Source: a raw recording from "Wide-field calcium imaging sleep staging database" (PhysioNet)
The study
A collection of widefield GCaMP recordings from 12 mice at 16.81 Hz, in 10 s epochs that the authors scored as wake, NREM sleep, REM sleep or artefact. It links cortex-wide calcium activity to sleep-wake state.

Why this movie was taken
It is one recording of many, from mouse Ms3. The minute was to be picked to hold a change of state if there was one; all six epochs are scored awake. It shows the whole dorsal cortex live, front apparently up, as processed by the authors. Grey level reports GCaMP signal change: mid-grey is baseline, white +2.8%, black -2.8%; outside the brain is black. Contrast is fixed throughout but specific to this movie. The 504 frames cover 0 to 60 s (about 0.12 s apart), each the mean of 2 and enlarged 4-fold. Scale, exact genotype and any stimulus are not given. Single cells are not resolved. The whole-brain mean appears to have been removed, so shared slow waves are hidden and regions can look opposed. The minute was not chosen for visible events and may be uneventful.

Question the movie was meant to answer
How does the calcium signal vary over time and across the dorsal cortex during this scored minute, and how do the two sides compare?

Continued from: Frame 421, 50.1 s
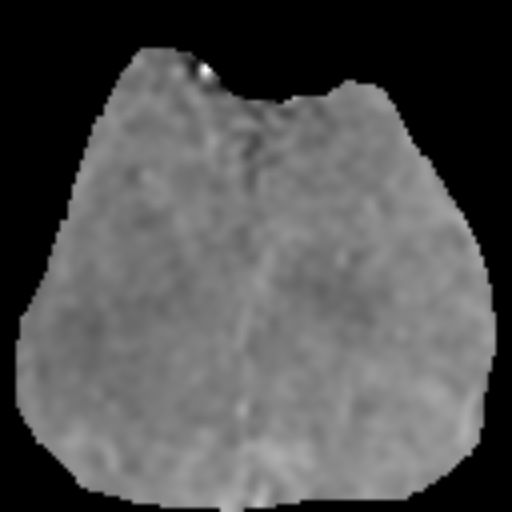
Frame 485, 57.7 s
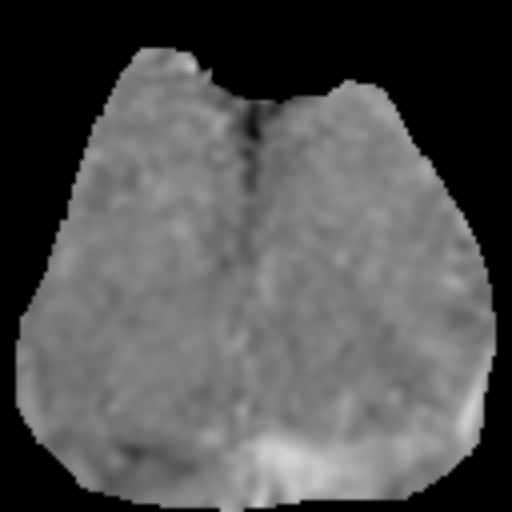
The mouse probably moves again from about 52.9 s, after a small shift at 51.9 s, and its somatosensory then frontolateral cortex probably becomes briefly more active. By 53.0 s the left posterior margin falls below range while the right posterior margin and lateral rim saturate, repeating the tilt-like pattern of 42.5 s, and the posterior brain keeps swinging until about 55 s.

Parietal-somatosensory cortex rises with the onset, to about 0.6% on the left and 0.3% on the right, and falls back by 54.3 s. From 53.9 s frontolateral cortex, probably motor and anterior somatosensory, rises by 0.4-0.5% almost equally in both hemispheres and lasts to about 55 s. Because this pair of matching patches stands above neighbouring cortex while the margins swing unequally, neither mean removal nor tilt explains it well; movement-related firing is plausible.

Most cortex is near baseline by 56 s, but at 56.7-57.4 s frontolateral cortex rises again on both sides, more on the right, as medial parietal and left lateral somatosensory cortex dip by about 0.3%. This opposition fades by 57.7 s without a clear shift, perhaps firing moving briefly from sensory toward motor areas. The posterior margins stay unequal and the anterior midline darkens, probably through sinus blood or residual tilt.

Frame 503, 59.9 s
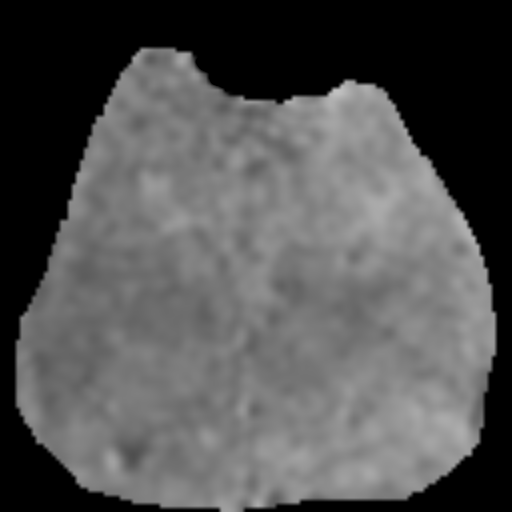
The back of the brain probably tilts once more and then settles, after which frontal and parietal cortex shift in opposite directions. By 58.4 s the right lateral rim and posterior margin saturate while the left posterior margin darkens, as at 53.0 s. Most of this reverses by 58.8 s, too fast for blood volume. The anterior midline's dark band varies alongside and is mostly gone by 59.2 s, so motion now explains it better than the sinus blood I offered at 57.7 s.

From 59.2 s medial parietal-somatosensory cortex dips on both sides, by about 0.3-0.4%, and laterally on the left only. By 59.5 s frontal, probably motor, cortex is raised by about 0.5% on the right, with only small left patches; both changes persist at 59.9 s. This returns the pattern seen at 56.7-57.4 s and is nearly the inverse of the map that followed the large movements. Firing may be shifting from sensory toward motor areas. A uniform mean subtraction could not create the regional contrast, although it hides which side of it moved, and blood absorption could contribute. Over the minute, the most abrupt left-right differences were mechanical, while the probable neuronal changes matched best medially and were left-biased over lateral somatosensory cortex.

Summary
Sensory input, neuromodulators and callosal axons normally coordinate firing across awake cortex. Here GCaMP pools that activity over many cells, but blood absorption and brain movement also shape the signal.

Somatosensory-parietal cortex was raised from 0.4 to about 3 s, equally on both sides medially at its first peak but left-biased laterally. It probably reflected movement-related firing that ended by 4.1 s. Motor and anterior somatosensory areas were low on both sides, deepest at 2-2.5 s, and recovered over some 20 s.

The brain probably shifted near 1 s and briefly at 6.9, 11.2, 15.9, 17.9 and 23.9 s. It rocked from 26.7 s and made its largest displacement at 27.9 s, after which the parietal rise and right frontolateral dip returned until about 30 s. The brain held an offset position until 42.5 s, then slipped past its earlier one. A parietal rise came at 42.8 s, further twitches at 44.1-51.9 s, a longer bout at 52.9-55 s with bilateral frontolateral activity, and a tilt at 58.4 s. At 56.7-57.4 s and from 59.2 s, parietal cortex was low and frontal cortex high.

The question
This movie answers it partly. Probable neuronal signals reached about 0.3-1% and lasted one to three seconds; the frontolateral level drifted over tens of seconds. In quiet samples, mirror-image medial parietal (r about 0.7) and frontolateral cortex (about 0.8) rose and fell together, whereas lateral somatosensory and visual areas did not. The best cases are the somatosensory rises at 0.5-2.3, 28.4-29.5 and 42.8 s, the frontolateral rise at 54.0-55 s, and the frontal-parietal opposition at 56.7-57.4 and 59.2-59.9 s. The clearest one-sided candidate is left lateral somatosensory cortex. The left posterior patch at 32.8 s was probably a displaced marginal vessel.

The most abrupt left-right differences, at 1.0, 6.9, 11.2 and 27.9 s, were mostly mechanical: they reversed quickly or followed vessel edges. In another minute from this mouse the right posterolateral cortex dips in the same brief way, but not in mouse Ms11, which suggests a local mechanical weakness. Mean removal hides shared waves, so hemispheric synchrony cannot be judged fully, and an all-wake minute cannot show how sleep differs.

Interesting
1. The brain apparently stayed displaced for about 14 s, then slipped back within half a second, mostly in one 0.12 s step, and overshot to an opposite, smaller offset that lasted to the end (compare 39.1 and 59.9 s). A held posture, a change in intracranial pressure or head-mount slip could do this. I am confident of the displacement, not its cause. Behaviour video, EMG and vessel tracking would test it.

2. After the three largest movements, near 1, 28 and 42.5 s, nearly the same map appeared: parietal-somatosensory cortex up, right frontolateral cortex down (spatial correlations about 0.7-0.85). The brain's offset was opposite after the third, and the rise at 28-30 s faded while the offset held, so displacement alone does not explain it. The map at 59.5 s is almost its inverse. Sensory and motor networks may alternate with behaviour. Confidence is moderate; unfiltered data, haemoglobin correction and non-calcium fluorophore controls would test it.

3. Lateral somatosensory activity was left-biased while medial parietal activity was often matched, as at 0.6 and 29 s. Unequal whisker or limb use could explain it, but motion near the right margin may mask the right side. Confidence is low. Tracking both whisker pads and limbs across many bouts, with motion correction, would show whether the bias follows behaviour.

